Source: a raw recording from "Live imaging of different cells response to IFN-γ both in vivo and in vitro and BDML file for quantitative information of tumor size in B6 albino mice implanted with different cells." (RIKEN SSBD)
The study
Mouse tumour cell lines carry a two-promoter interferon sensing probe. Interferon-responsive DNA elements drive a red mCherry-Akaluc fusion, and the constitutive PGK promoter drives nuclear Turquoise-GL as a reference. The cells were filmed in culture and as tumours in mice.

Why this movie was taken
It is one field from the untreated arm of a proliferation assay; no IFN-γ was added. Mouse BrafV600E melanoma cells carrying the GAS version of the probe sit in a glass-bottom 96-well plate. Left panel: DIC. Right panel, same 327 µm wide field: cyan is nuclear Turquoise-GL, red is mCherry-Akaluc under GAS repeats; overlap looks whitish. Widefield, 40x, one plane, 0.64 µm per pixel, 11 frames nominally 2 h apart, from 0 to 20.6 h (first interval 2.6 h). Time since plating is unknown. Single cells cannot always be followed between frames. DIC shading was removed and red lightly smoothed. Red has few counts and is stretched far more than cyan, so visible red does not by itself mean interferon stimulation. There is no registration, fluorescence background or bleaching correction.

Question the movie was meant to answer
Without added IFN-γ, how do cell number, arrangement and the two reporter signals behave over about 20 h?

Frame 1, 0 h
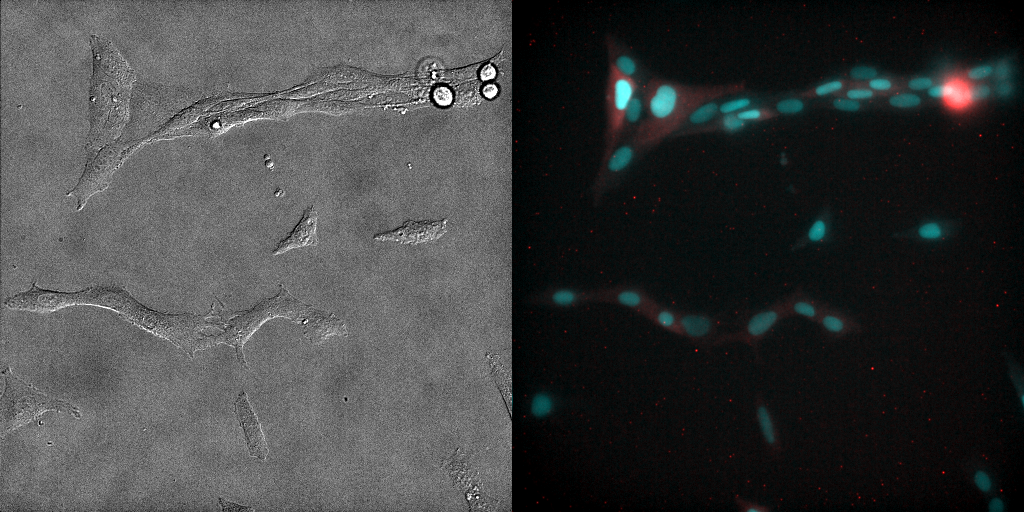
These are mouse melanoma cells whose BrafV600E mutation keeps MAPK signalling on and favours division with little need for outside growth signals. In the probe, PGK-driven Turquoise-GL marks every nucleus. IFN-γ normally activates STAT1 through its receptor and JAK kinases, and STAT1 dimers bind the GAS repeats to switch on mCherry-Akaluc. With no IFN-γ added, the movie tests how the cells grow and arrange themselves, and how much the reporter leaks.

The culture is sparse, with roughly three dozen nuclei and much bare glass. Most cells adhere to one another in two strands, a thick upper one and a thin lower chain, while a few spindle-shaped or angular cells lie alone. Nuclei in the upper strand are stretched along its axis, so these cells are probably elongated under shared tension. Turquoise differs between nuclei, probably through unequal reporter expression. The brightest, including one very large nucleus that may be polyploid, sit at the strand's broad end, where cytoplasmic mCherry is also visible. Given the display stretch, this faint mCherry fits basal promoter activity.

Rounded, refractile cells sit on the other end of the strand, and one coincides with the strongest mCherry. Rounding thickens the cytoplasm, and death can add autofluorescence, so this need not be interferon signalling; one frame cannot separate mitosis from death.

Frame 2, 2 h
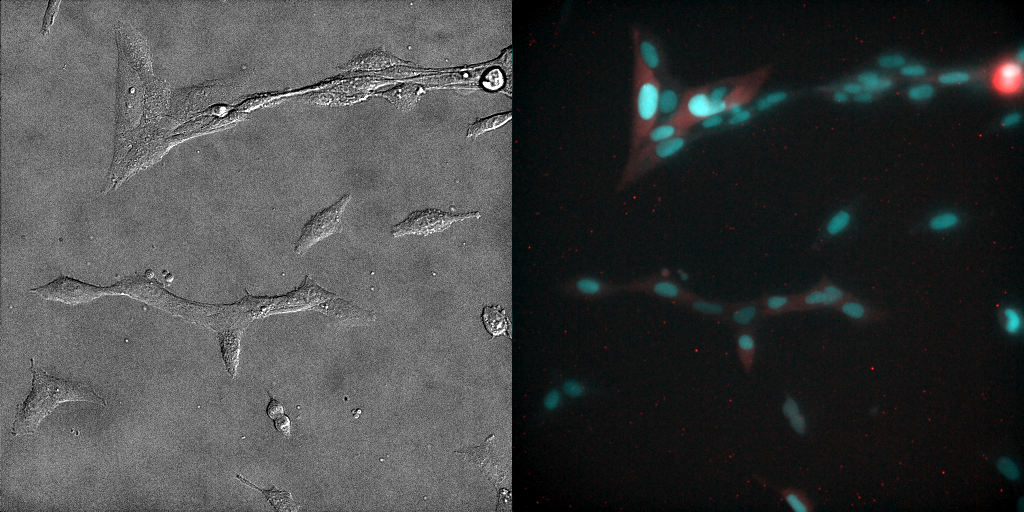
The melanoma cells are rearranging and dividing. Much of the apparent displacement is a common field shift, so cells lost or gained at the borders say little about death or growth. Within the upper strand, nuclei have gathered into two clusters joined by a thin cable, suggesting that cells slide along one another while adhesions keep the strand continuous under tension.

The lower chain has gone from seven nuclei to nine, counting a new branch. Its two largest nuclei have probably each given two smaller ones, though parents cannot be matched with certainty. The branch is an mCherry-containing cell whose compact bright nucleus probably lay within the chain before. The angular cell at the left border shows two nuclei in place of one, so it has divided or become binucleate.

Below the chain, the formerly isolated spindle cell, matched by position, has become a compact two-lobed body with dim Turquoise spread through it. That fits late mitosis, when nuclear envelope breakdown releases the reporter, though blebbing death is possible.

The strongly mCherry-bright cell, probably the same one, is still round after about 2.6 h and has shifted along the strand. Such long rounding argues against ordinary mitosis and favours a loosely attached, stressed or dying cell. mCherry elsewhere remains weak and patchy, with no culture-wide induction.

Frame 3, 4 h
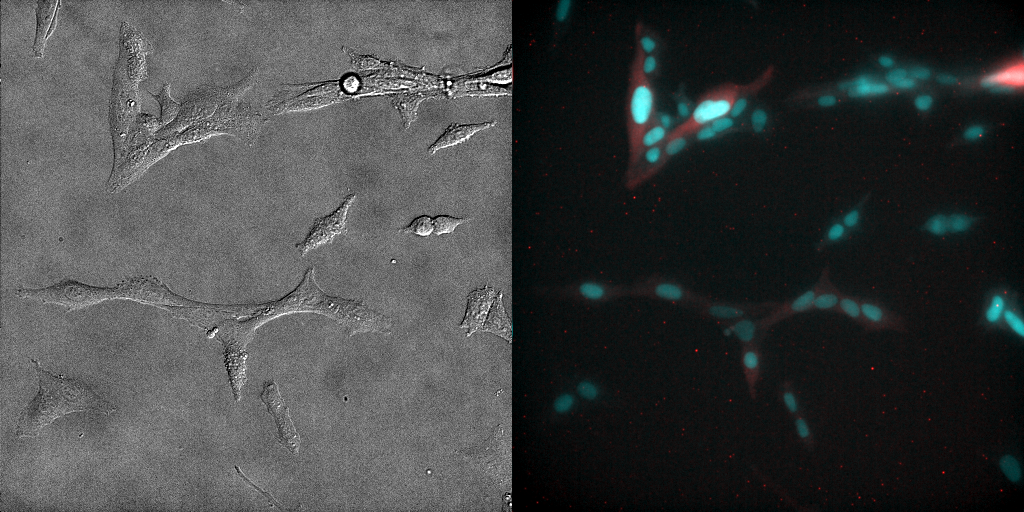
The melanoma cells are proliferating without IFN-γ, as expected with BrafV600E driving MAPK signalling. Below the lower chain, the two-lobed body has respread as an elongated pair with two compact Turquoise nuclei, so it was completing mitosis, not dying. The middle isolated spindle cell's single nucleus has been replaced by two smaller ones. Its neighbour is now two-lobed with Turquoise diffused through both halves, probably in cytokinesis before the reporter is fully re-imported. Pairs of small nuclei in the upper cluster suggest divisions there too, though crowding prevents certain matching.

The upper clusters have pulled apart: the taut cable has thinned or broken, and flattened protrusions now face each other across a narrow gap. Contractile pull and cell migration probably outweighed adhesion there.

The mCherry-bright cell at the border, probably the same one, is now tapered and spread. That weakens my earlier stressed-or-dying reading. Other cells keep weak mCherry, so division has brought no general GAS activation.

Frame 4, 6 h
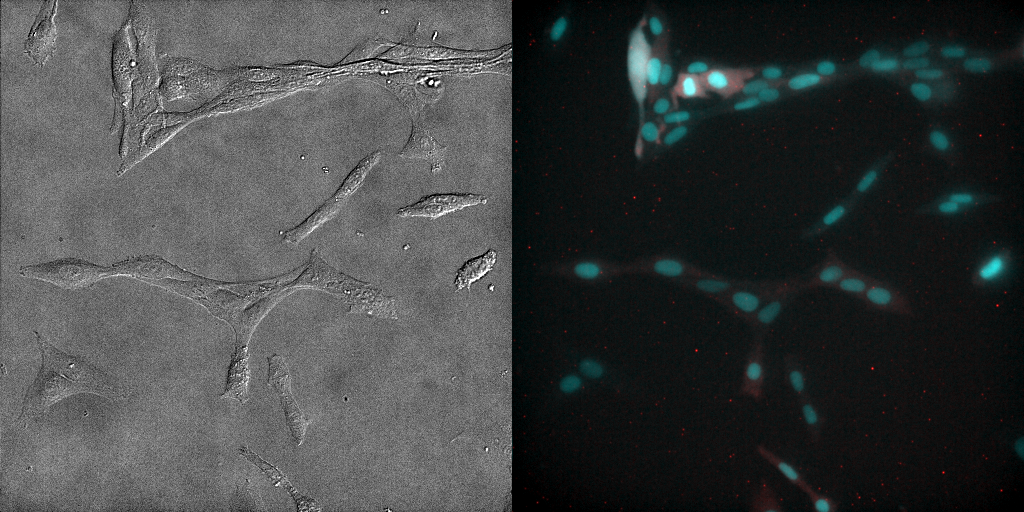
The melanoma cells keep dividing, and the broken upper strand has healed. At its broad end, one cell's large, very bright nucleus has been replaced by two smaller bright ones in shared mCherry-containing cytoplasm. That cell probably divided, so its large nucleus may have reflected G2 DNA content rather than stable polyploidy. In its bright neighbour, Turquoise now fills the cell body and a thin process. Nuclear envelope breakdown in mitosis would release it, but the cell is still elongated, so nuclear rupture or dying remains possible.

The two-lobed isolated cell now has two compact nuclei, confirming division, while the middle pair of daughters has elongated and separated.

A continuous cable again joins the upper clusters, so protrusions probably re-formed contact. The lower chain keeps about nine nuclei; one has probably slid toward its junction, which is migration, not division.

The mCherry-bright border cell is no longer visible, and its fate is unknown. Elsewhere, mCherry shows no culture-wide induction.

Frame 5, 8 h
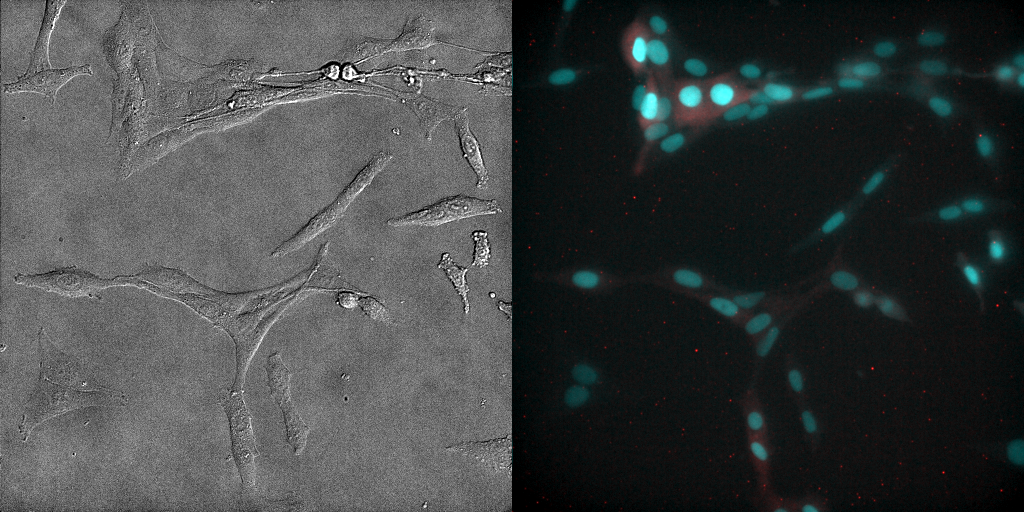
The melanoma cells are still dividing without IFN-γ. At the strand's broad end, the bright elongated cell whose Turquoise had filled its cytoplasm is replaced by two compact bright nuclei, one above the other, each in mCherry-containing cytoplasm. It was therefore probably dividing while elongated, which argues against my dying or ruptured-nucleus alternative. The bright nuclear pair beside it is now rounder and lies in wider, flatter cytoplasm with no clear boundary, so incomplete cytokinesis remains possible.

At the right, a very bright isolated cell has become two small, separated cells with bright nuclei, as expected if daughters inherit the reporter. Two more divisions are probably finishing: a refractile pair in the upper strand, and a rounded pair with diffuse Turquoise at the lower chain's outer end. Another nucleus from that end has probably moved toward the junction.

The lower branch has lengthened and holds two nuclei, through division or fusion of neighbouring chains. mCherry stays weak and confined to certain cells, consistent with basal activity.

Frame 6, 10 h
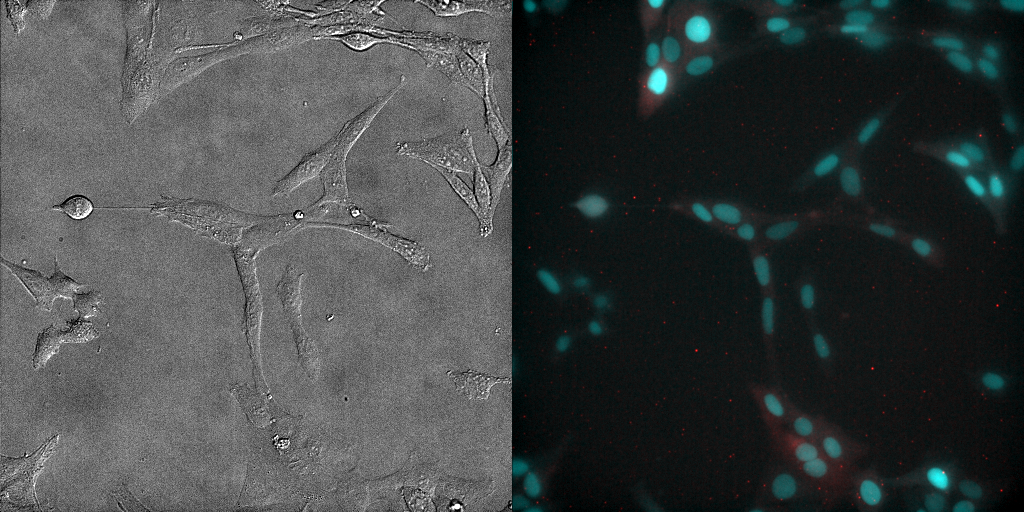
The melanoma cells continue to divide while linking into a larger network. At the lower chain's free end, a spread cell has rounded up almost in place, still tethered by a thin thread, probably a retraction fibre. Turquoise fills its body, so it is probably in mitosis after nuclear envelope breakdown. At the opposite end, the rounded pair has become two elongated cells with compact nuclei, confirming that division. In the lower-left group, two dim nuclei are replaced by several smaller ones in ragged, partly spread cells; division is likely, but fragmentation remains possible.

The middle daughters are now joined to the chain through a cell extending between them. At the right, two separate pairs have spread and gathered into a four-nucleus cluster, so migration and adhesion probably build these contacts.

Only one of the bright upper nuclear pair is identifiable, leaving cytokinesis unresolved. A lower mCherry-containing cluster has come into view largely through field shift; most other cells remain weak, giving no sign of culture-wide GAS induction.

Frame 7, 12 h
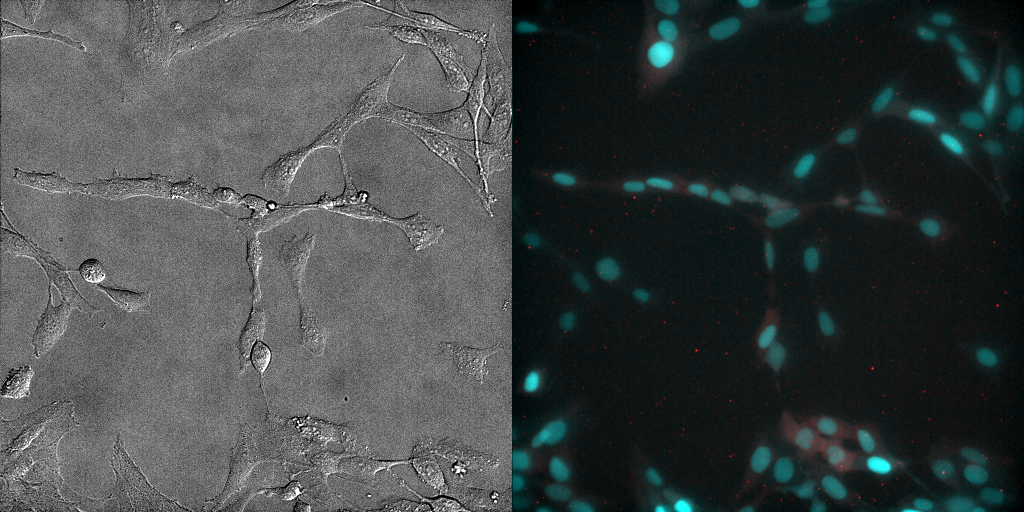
The melanoma cells are still dividing, and their chains are joining into longer loops. At the free end, the rounded cell is gone and an elongated, multi-nucleate-looking strand of cells with compact nuclei extends past its old place, so it probably divided and its daughters respread along their neighbours. In the lower-left group, smoother, spread cells with intact nuclei make my fragmentation alternative unlikely.

New rounding suggests further mitoses: Turquoise fills a round cell in that group and another on the downward branch, still tethered by a thin thread. Near the junction, Turquoise is diffuse in two lumpy bodies, which fits late division, though blebbing is possible.

Along the oblique chain, a large nucleus has probably given rise to two smaller ones, linked by a thin process. Two bright-nucleus cells from the right-hand cluster have stretched into this chain, showing contact-building by migration.

mCherry remains strongest in the lower cluster and weak elsewhere, with no culture-wide GAS induction. Field shift brings in more cells below, so total counts would overstate growth.

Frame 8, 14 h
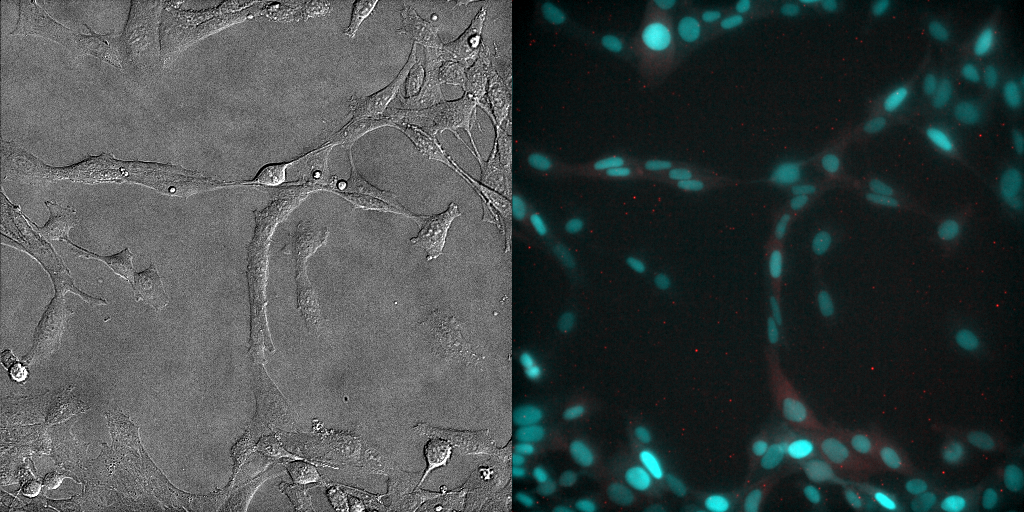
The melanoma cells are still dividing, and their chains are closing into loops. On the downward branch, the tethered round cell is gone and two slim nuclei lie against each other, so it probably divided and its daughters respread along the branch. The branch now meets the lower cluster where only the thread ran before. An mCherry-containing cell with one nucleus spans this gap, probably having crawled out of the cluster.

In the lower-left group, the round cell has been replaced by spread cells with compact nuclei, supporting division. At the chain junction, diffuse Turquoise has given way to compact nuclei, which weakens the blebbing alternative. The oblique chain's free end now touches this junction, where a cell, probably that chain's end cell, has rounded with Turquoise filling its body, suggesting mitosis.

A bright left-edge cell is now refractile with two bright lobes, and a tethered round cell at lower right has patchy Turquoise; mitosis or death could explain either. mCherry remains weak, without culture-wide GAS induction.

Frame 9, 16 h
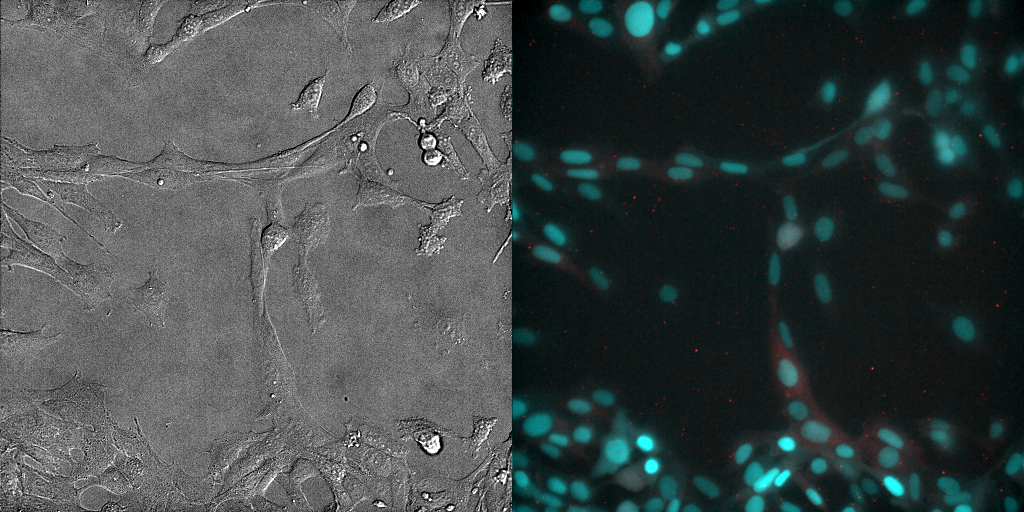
The melanoma cells are still dividing, and daughters are sliding apart along existing chains. On the downward branch, the two slim nuclei that lay together are now well separated lengthwise, as expected if daughters crawl along their neighbours. Above them, an elongated mCherry-containing cell has rounded in place with Turquoise throughout its body, probably entering mitosis. Its whitish overlap could reflect thicker cytoplasm rather than GAS induction. The mCherry-containing cell that bridged the gap has moved farther up the branch.

In the lower-left group, one very bright nucleus has probably given rise to two compact bright ones. The ragged cell beyond the junction now has two smaller nuclei, also suggesting division. At the junction, the round cell has been replaced by elongated nuclei along a taut cable, with uncertain matching. At the cable's outer end, a smooth club-shaped cell has Turquoise filling its body and its long trailing process. It lies where the bright-nucleus cell of the oblique chain was, so that cell has probably entered mitosis while still drawn out along the cable.

A refractile pair with lumpy Turquoise at upper right could be dividing or dying. The tethered cell at lower right remains refractile with hazy Turquoise, which shifts the balance toward death. The left-edge bright cell is no longer visible, fate unknown. There is still no culture-wide GAS induction.

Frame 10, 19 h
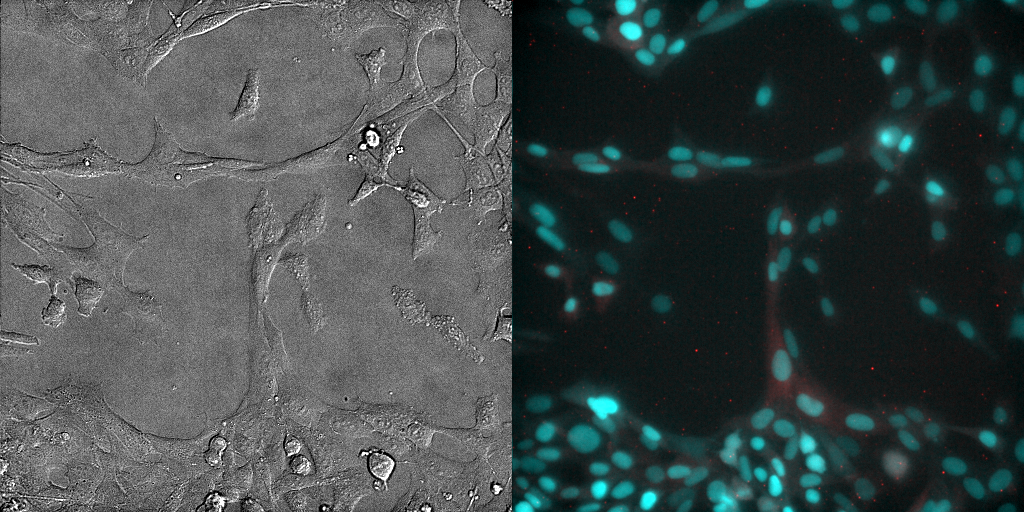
The melanoma cells are dividing in a burst along the downward branch. Its round mCherry-containing cell has been replaced by two compact nuclei that are brighter than their slim neighbours, supporting mitosis. Beside the branch, two single nuclei have become four smaller ones, and the isolated cell on the right now has two. The very large bright nucleus in the upper strand has probably given two as well. At left, three compact nuclei sit in ragged, mCherry-containing cells, probably newly divided, though their parents cannot be matched. The lower cluster holds a two-lobed cell with diffuse Turquoise, which fits late division.

The branch's upper end now stops just short of the horizontal chain, so that contact has probably loosened, perhaps as mitotic rounding weakened adhesion.

At the junction, a refractile body is surrounded by small blebs, favouring death. It could come from the earlier lumpy pair or from the Turquoise-filled club-shaped cell, which lay about as near. The brightest lower-left pair cannot be followed: a very bright irregular mass, about a third larger in area than the two nuclei together, lies at the edge of the group, while two compact bright nuclei lie deeper in the cluster. The mass may therefore be overlapping nuclei of several cells rather than that pair left undivided. mCherry remains localised, without culture-wide GAS induction.

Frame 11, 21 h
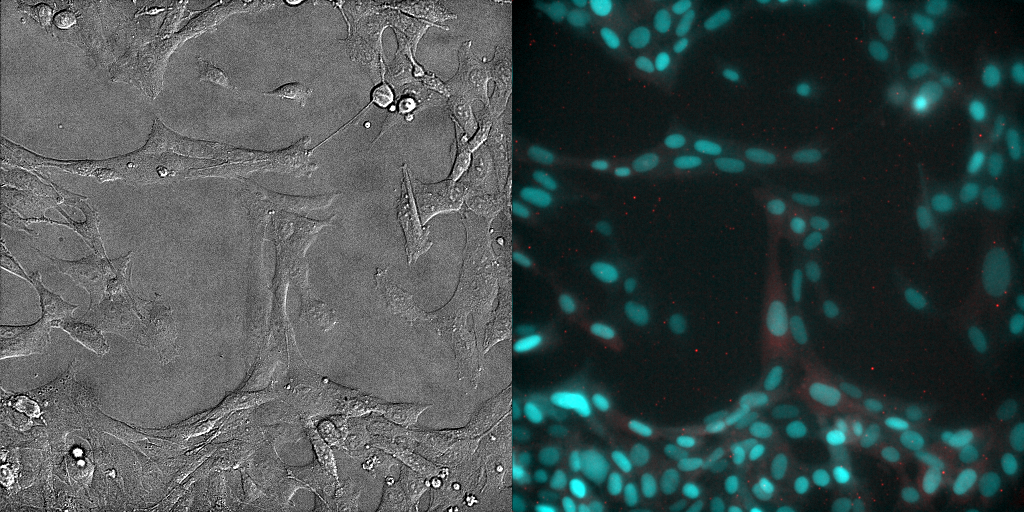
The horizontal chain has broken away from the right-hand junction, while melanoma cells elsewhere keep dividing. The chain now ends in a blunt, spread cell, with one thin thread, about 50 µm long, running to a round cell near the old junction. Pull along the chain and loss of adhesion by rounding cells may have caused the break, but the order of events is not visible. The chain holds about ten nuclei against nine before. Two of them are small, compact and side by side, probably new daughters, so it was remodelled with at most slight growth. The round cell that holds the thread is smooth with hazy Turquoise, which fits mitosis as well as death. Its neighbour is refractile, very bright in Turquoise and blebbed, which favours death.

The isolated cell above the chain has been replaced by two separated cells with smaller nuclei, so it probably divided. At left, the ragged cells have elongated and spread, as expected of new daughters. The very bright lower-left mass is smoother but still undivided, leaving overlapping nuclei or failed separation open.

After about 20 h, divisions have built crowded cords around open glass, although field shift inflates the counts. mCherry stays weak and localised, consistent with basal GAS activity.

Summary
BrafV600E keeps MAPK signalling on, so these melanoma cells divide without IFN-γ. PGK-driven Turquoise marks nuclei and spreads through the cell when the nuclear envelope breaks down in mitosis; GAS-driven mCherry would rise with STAT1 activation. At 0 h, about three dozen cells lay in two strands or alone. The lower chain went from seven to nine nuclei by 2 h, a rounded cell probably divided between 2 and 4 h, and likely divisions followed throughout: in isolated cells (2–8 h), in the bright end of the upper strand (4–8 h), and along the downward branch (12–19 h). Daughters respread and slid along neighbours. Cell pull and adhesion probably kept remodelling the network: the upper strand parted at 4 h and rejoined by 6 h, the lower chain branched, met a lower cluster by 14 h and touched the right-hand junction, then broke away from it by 21 h. By the end, crowded cords bordered open glass. Some rounded cells near that junction, at least one of them blebbing, probably died. mCherry stayed mostly weak and localised.

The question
The movie answers this partly. Cells proliferate without added IFN-γ: single nuclei give way to pairs of smaller ones at 4, 6, 8, 19 and 21 h, and segmented nuclei rise from about 35 to about 145. Two other untreated fields also rise three- to fourfold. The growth rate cannot be read from this, because the field shifts by about 90 µm in all, half of it between 8 and 10 h, bringing in a dense lower cluster, and cells crawl in. The other fields shift the same way, so this is a stage movement, not migration. Arrangement is clearer: strands become linked cords that break and re-form (4, 6, 14 and 21 h). Turquoise persists but varies between cells. mCherry shows no culture-wide rise: the typical signal around nuclei stays flat or falls slightly, as in the other two fields. The strongest signal, in one border cell at 0–4 h, is unexplained. This fits basal GAS activity, but stretched, uncorrected fields without a treated comparison cannot quantify leak.

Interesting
First, mCherry stays patchy, with positive cells next to negative ones at 6, 10 and 16 h. Cells brighter in Turquoise also tend to have more mCherry around the nucleus (rank correlation about 0.5–0.7 in each frame), so part of the patchiness probably follows overall reporter expression, through integration site or copy number, or cell thickness and blurred light. Other untreated fields also contain strong mCherry in a few spread cells and in piled-up clumps, so a bright cell need not be dying or stimulated. Confidence is high in the patchiness, low in its cause. Measuring mCherry/Turquoise ratios in tracked lineages, with a JAK inhibitor and a GAS-mutant probe, would separate these.

Second, some cells seem to divide within chains without losing them: a rounded cell stays tethered by a thread (10 h) and nuclei lie to either side of its place at 12 h, and daughters on the branch end up separated lengthwise (14–16 h). Retained contacts may guide respreading, and perhaps spindle orientation. Confidence is moderate; imaging every few minutes with labelled membrane and tubulin would test it.

Third, the chain breaks near rounded, possibly dying cells (19–21 h). Rounding may weaken adhesion, or detachment may cause the rounding: in other cells, partial loss of adhesion is enough to trigger rounding that resembles mitosis (PMC10165398). Confidence in the break is high, in the cause low. A death dye with faster imaging would give the order of events; lowering myosin activity would test whether contractile pull is needed.

